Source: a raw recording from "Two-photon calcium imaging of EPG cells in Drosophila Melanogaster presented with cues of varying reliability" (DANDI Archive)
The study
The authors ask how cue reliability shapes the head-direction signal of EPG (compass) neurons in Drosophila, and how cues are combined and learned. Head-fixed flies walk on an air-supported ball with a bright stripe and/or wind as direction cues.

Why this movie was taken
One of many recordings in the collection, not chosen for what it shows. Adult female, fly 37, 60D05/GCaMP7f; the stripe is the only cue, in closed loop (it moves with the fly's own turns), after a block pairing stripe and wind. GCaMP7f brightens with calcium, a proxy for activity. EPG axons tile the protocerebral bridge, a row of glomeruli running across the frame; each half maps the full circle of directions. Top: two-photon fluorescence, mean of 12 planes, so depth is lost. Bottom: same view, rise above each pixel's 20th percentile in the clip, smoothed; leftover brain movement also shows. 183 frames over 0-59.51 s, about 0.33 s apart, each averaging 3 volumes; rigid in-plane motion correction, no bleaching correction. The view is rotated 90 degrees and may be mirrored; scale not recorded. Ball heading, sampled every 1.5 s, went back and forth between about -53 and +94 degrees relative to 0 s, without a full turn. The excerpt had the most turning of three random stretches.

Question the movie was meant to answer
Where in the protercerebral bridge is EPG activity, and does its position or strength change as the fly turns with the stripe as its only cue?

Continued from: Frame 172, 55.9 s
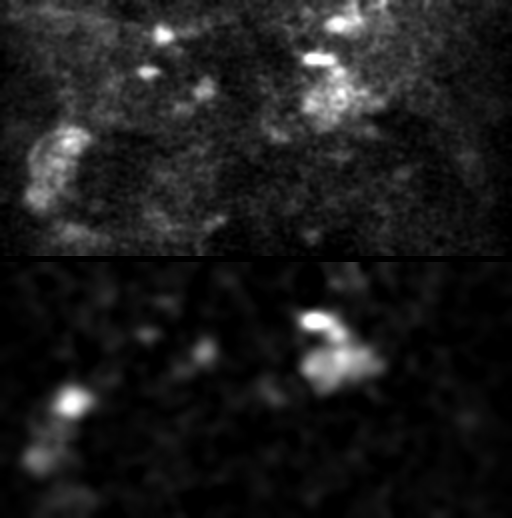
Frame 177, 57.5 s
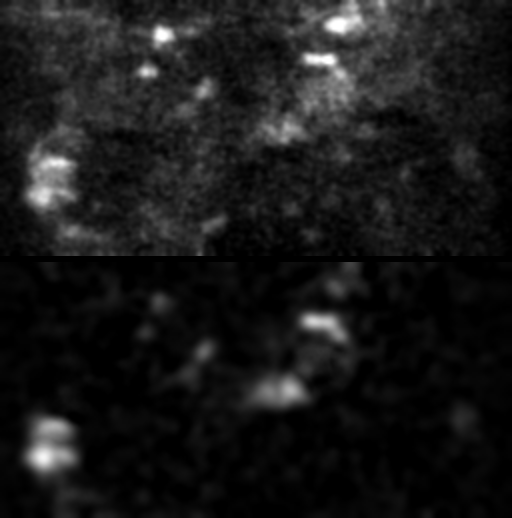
The compass bump holds at the backward end for about a third of a second, then rotates outward again by roughly one and a half to two glomeruli in 1.3 s. In the first half, the inner EPG glomerulus stands nearly alone at 56.2 s. Its outer neighbour joins at 56.6 s and leads at 56.9 s, and by 57.5 s the outermost glomerulus is strongest with that neighbour still active. The second half follows in step: its lateral part fades first, then the intermediate glomerulus empties as the midline-side one takes over.

The fly turned outward again, its recorded heading rising from 31 degrees at 55.5 s to 59 at 57.0 s. The opposite PEN neurons probably drove the smooth neighbour-to-neighbour handover. The faint far-lateral site returns with the outward move, further supporting wrap-around.

Above the second half, the upper spot rises and fades with the intermediate glomerulus, fitting its assignment. The lower spot dims as the midline-side glomerulus gains, so my assigning it to those EPG neurons was probably wrong.

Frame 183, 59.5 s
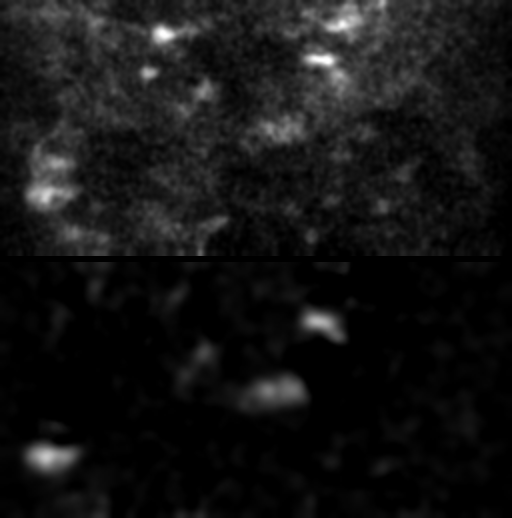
The compass bump stops rotating and settles at the outward end, narrowing over two seconds. In the first half, the outermost EPG glomerulus stays in the lead, strongest at 57.9-58.2 s, while its inner neighbour dips, briefly recovers and fades almost to its baseline by 59.5 s. The second half keeps its peak in the midline-side glomerulus, which dims modestly and extends slightly inward as the intermediate one stays silent.

The fly was turning little, with recorded heading of 67 degrees at 58.5 s against 59 at 57.0 s, so weak PEN drive probably remains while recurrent excitation and stripe input hold the bump and inhibition clears its flank. The neighbour's brief recovery suggests continuing weak activity rather than only GCaMP7f decay. Narrowing and dimming together suit lower overall drive, as in a slowing fly.

The far-lateral site nearly disappears although the bump stays outward, so I overstated the support for wrap-around. Across the clip, the bump's position follows the fly's recorded heading closely, while its strength has no simple relation to turning. Because the stripe moves with the fly, stripe input and self-motion cannot be told apart here.

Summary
EPG neurons store the fly's direction as one bump of activity, copied into each half of the protocerebral bridge. In other work, recurrent excitation and Δ7-relayed inhibition sustain the bump, PEN neurons rotate it during turns [PMC5440168], and ring neurons anchor it to visual cues. Here the two copies moved the same way along the bridge throughout: when one moved away from the midline, the other moved toward it. The bump moved outward in the first half until about 4 s and fell to under half its usual strength by 5.6 s, while recorded heading stayed at 33-34 degrees until at least 4.5 s. It then swept back about two glomeruli by 6.5 s as the fly turned back. From about 8 to 48 s it swung repeatedly over three to four glomeruli, with short holds such as 23.5-25.5 and 40.5-42.5 s. Most swings passed between neighbours. From 48 to 55.6 s it stayed near the outward end with brief slips, swung back at 55.9 s, returned by 57.5 s and narrowed there by 59.5 s. These swings follow the fly's alternating turns.

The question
The movie answers most of this. EPG activity forms one compact bump per half, usually over one to three glomeruli. Its position changes with the fly's turns: in both halves it correlates with recorded heading at about 0.93, with the bump following by roughly 0.3 s and one glomerulus standing for about 40-60 degrees. The far backward position at 18.0 s meets a heading of -53 degrees, and the long outward stay begins as heading reaches 94 degrees at 48 s. Strength changes too, most plainly in the fading and recovery at 5.6-6.5 s, but it bears no simple relation to how much the fly turned. Heading is sampled every 1.5 s, so quick swings are only partly tested. Because the stripe moves with the fly, anchoring to it cannot be separated from self-motion, and nothing within this clip tests the effect of wind pairing.

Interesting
1. The bump faded at 2-6 s while the fly hardly turned, drifted outward by up to a glomerulus, then swept back to match heading once the fly turned. Low drive in a still fly may weaken the bump and let it drift, with the stripe or renewed self-motion correcting it. A dim bump persisted in raw fluorescence, so the estimate was probably not lost. Nearby spots dimmed by a quarter to a third, so a depth shift may contribute. In another fly of this collection, the bump dimmed but kept its place during stillness with the stripe. Faster imaging with ball speed, in stripe and darkness, would test this.

2. Strength often differed with position and between halves: at 36.9 s only the second half was weak. Uneven GCaMP7f loading, axon depth or baseline is more likely than a true directional bias. A co-expressed calcium-insensitive fluorophore, plus rotating the stripe's offset, would test this.

3. Spots above the second half changed selectively. The upper one followed the intermediate glomerulus only loosely; the lower one was brightest when the bump was outward but outlasted the bump's departures. Either may be an EPG neurite. Confidence is low, because local brain movement could contribute. Single-cell labelling and plane-by-plane imaging with a structural marker would test it.

